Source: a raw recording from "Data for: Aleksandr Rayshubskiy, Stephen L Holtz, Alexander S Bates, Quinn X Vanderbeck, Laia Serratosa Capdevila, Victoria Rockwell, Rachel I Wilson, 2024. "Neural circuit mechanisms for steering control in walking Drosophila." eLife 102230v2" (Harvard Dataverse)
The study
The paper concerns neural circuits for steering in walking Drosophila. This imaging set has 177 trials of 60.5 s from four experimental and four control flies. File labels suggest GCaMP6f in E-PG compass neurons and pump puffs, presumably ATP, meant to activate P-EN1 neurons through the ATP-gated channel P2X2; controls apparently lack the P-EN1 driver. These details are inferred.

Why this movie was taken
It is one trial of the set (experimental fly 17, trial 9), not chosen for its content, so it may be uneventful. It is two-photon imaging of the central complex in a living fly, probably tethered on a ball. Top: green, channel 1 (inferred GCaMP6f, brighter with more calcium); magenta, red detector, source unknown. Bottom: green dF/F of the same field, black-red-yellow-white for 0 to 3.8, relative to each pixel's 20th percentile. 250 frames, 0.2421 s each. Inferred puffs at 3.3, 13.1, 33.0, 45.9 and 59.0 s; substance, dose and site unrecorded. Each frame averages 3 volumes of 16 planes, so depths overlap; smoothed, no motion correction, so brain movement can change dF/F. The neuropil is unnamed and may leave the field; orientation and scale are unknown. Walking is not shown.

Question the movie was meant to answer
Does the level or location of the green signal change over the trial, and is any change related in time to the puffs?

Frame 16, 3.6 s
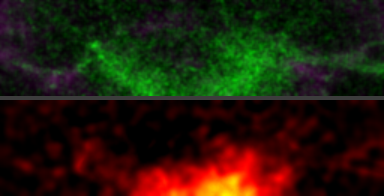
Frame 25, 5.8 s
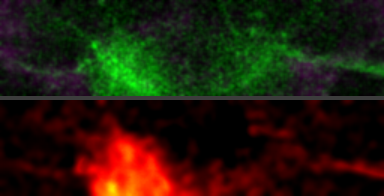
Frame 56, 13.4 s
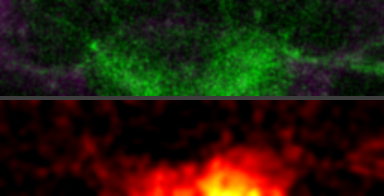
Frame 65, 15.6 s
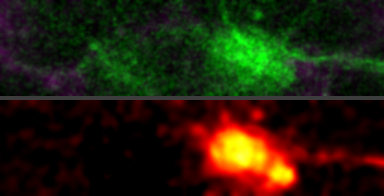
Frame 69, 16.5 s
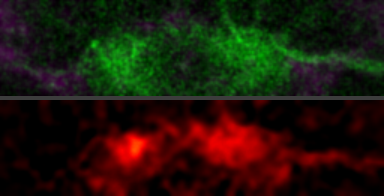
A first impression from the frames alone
After each displacement the E-PG bump comes back to the flank it held before the puff, by either route. In the frames, the bump is on the landmark flank before puffs 1 (weak, subsiding), 2 and 3. It was there weakly at 44.7 s before puff 4. After each surge on the lower far flank it is back on the landmark flank: by 5.8 s, about 17 s, 39.1 s and 48.1 s. Two returns cross the lower ring and two cross the top. The notes treat each return as an unrelated turn. Inference: the return may be corrective steering. A fly holding a goal heading would read the displaced bump as an error and turn until the bump is back. If the puff moves the bump by roughly half the ring, the error is nearly equal in both directions, which would explain why the route varies while the end point does not. In other work, flies make such compensatory turns after the compass is perturbed. Against this, the landmark flank is a common site anyway, only four returns are seen, and the delays vary from about 2 to 6 s.

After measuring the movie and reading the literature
Displaced compass bump often revisits its starting place
After a puff knocks the fly's internal compass signal round its ring, the signal came back to where it had been after 2 of 4 testable puffs, but tests here could not tell this from the signal visiting its favourite spot, and the source paper already reports such returns as corrective turns.

Two tests that the claim needs went against it or could not be run. Walking is not shown, so no corrective turn can be checked. When each puff's outcome was scored against another puff's starting angle, fly 17 did no better for its own angle: 6 of 9 returns against 6.2 expected. That test has low power, because most puffs began on the same flank.

E-PG neurons carry the fly's heading estimate as one bump of activity on a ring, and exciting P-EN1 neurons pushes it. The first reader proposed that the bump always comes back to the flank it had left, by either route, perhaps because the fly steers back to a goal.

The push is plain: 5 of 5 puffs send the bump to one lower-right site with no image movement to explain it. The return is partial: 2 of 4 testable puffs. Puff 1 returns clearly at 2.5 s. Puff 2 returns briefly and faintly. Puff 3 goes over the top and turns back short. Before puff 4 the weak bump was already on the right, so its later left-flank visit is not a return to where it had just been. A stricter dwell gives 0 of 4. The two routes are real.

In this movie the bump spends no more time near its pre-puff angle after puffs than at other times, and the left flank is its commonest place. Spontaneous displacements come back too.

Other movies are mixed. Trial 8 has fast, strong returns. Two fly 19 puffs begin near the top and return there, which a single favoured flank does not explain. But the control returns after 4 of 5 fully testable pulses, much like the experimental flies' 13 of 17.

Depth averaging, the oblique cut-off ring and per-pixel dF/F cannot make the bump move between sites, which raw frames show. They can blur lower angles and tip marginal returns.

The source paper already reports the phenomenon: the bump jumps, the fly makes a compensatory turn, and the bump returns in 40% of trials by either rotation. It also says jumps go to the same location and puffs were timed by hand to make them large, so the shared starting place is partly chosen. Its few control jumps returned 35% of the time, attributed to the same goal correction. A visual-perturbation paper shows the same corrective logic.

My reading: a stereotyped jump, then movement through a favoured flank, with known compensatory turns possible on some puffs. Nothing here is established as new.

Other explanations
1. Wandering plus a favoured flank and chosen puff times, with no goal-linked return at all in this movie: about 50%; it is nested within the best explanation. For: occupancy, swap test, spontaneous return rate, control, and the paper's 35% control return rate against 40% of experimental trials. Against: the paper finds turn direction depends on jump direction, and two fly 19 puffs return to the top.
2. Goal-directed compensatory turn after every puff, as first proposed: about 15% here. Literature supports it as a phenomenon; this movie's puffs 3 and 4 and the swap test do not.
3. Passive relaxation of the ring after P-EN1 drive ends, with no turn: about 10%. Against: long-way routes of puffs 2 and 3 and variable delays; not excludable without ball data.
4. Motion, saturation or bleaching: under 3%.
5. Decoder, projection or averaging. Planes and depths are averaged, the ring is oblique and its bottom cut off, F is each pixel's own 20th percentile, and each frame averages 3 volumes. These cannot create the left/right/top movements seen in raw frames, but can merge lower-ring angles, bias a favoured sector, and decide marginal returns such as puff 2 (per-sector normalization shifts angles up to about 50 deg).

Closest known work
Nearest: PMC12279373 (source; opened). Same preparation, P-EN1/P2X2 puff and bump return, with ball rotation and DNa02 recording. Differs in pooling trials and reporting a shortest-path turn on average. What is left as new: nothing established; only the single-puff observation that two journeys in this movie went over the top, the longer way.
PMC10881393 (opened in passages): +/-90 deg virtual rotations displace the E-PG bump during menotaxis and flies typically turn back to their previous heading. Same logic, visual perturbation.
PMC10881397 (not opened): heading-to-steering conversion with chemogenetic stimulation; details not checked.
Green et al. 2019: cited by the source for P-EN1-evoked jumps and compensatory turns; not found in search, known only through the source.

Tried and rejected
Motion, saturation, repeated frames, drift: rejected as causes. Stricter 3-frame dwell removes both returns in the main movie; 2 frames is near the paper's 0.5 s. Decoder changes leave the main count unchanged but not trial 8's. Swap of pre-puff angles between puffs: no specificity in any fly, but only 4-9 puffs each, and fly 17's start sites are mostly alike, so power is low. Spontaneous displacements as a null return at 57-97% in the opened movies, from few overlapping starts, so no p value is claimed. A check stopped with an error before the control; a check reran it.

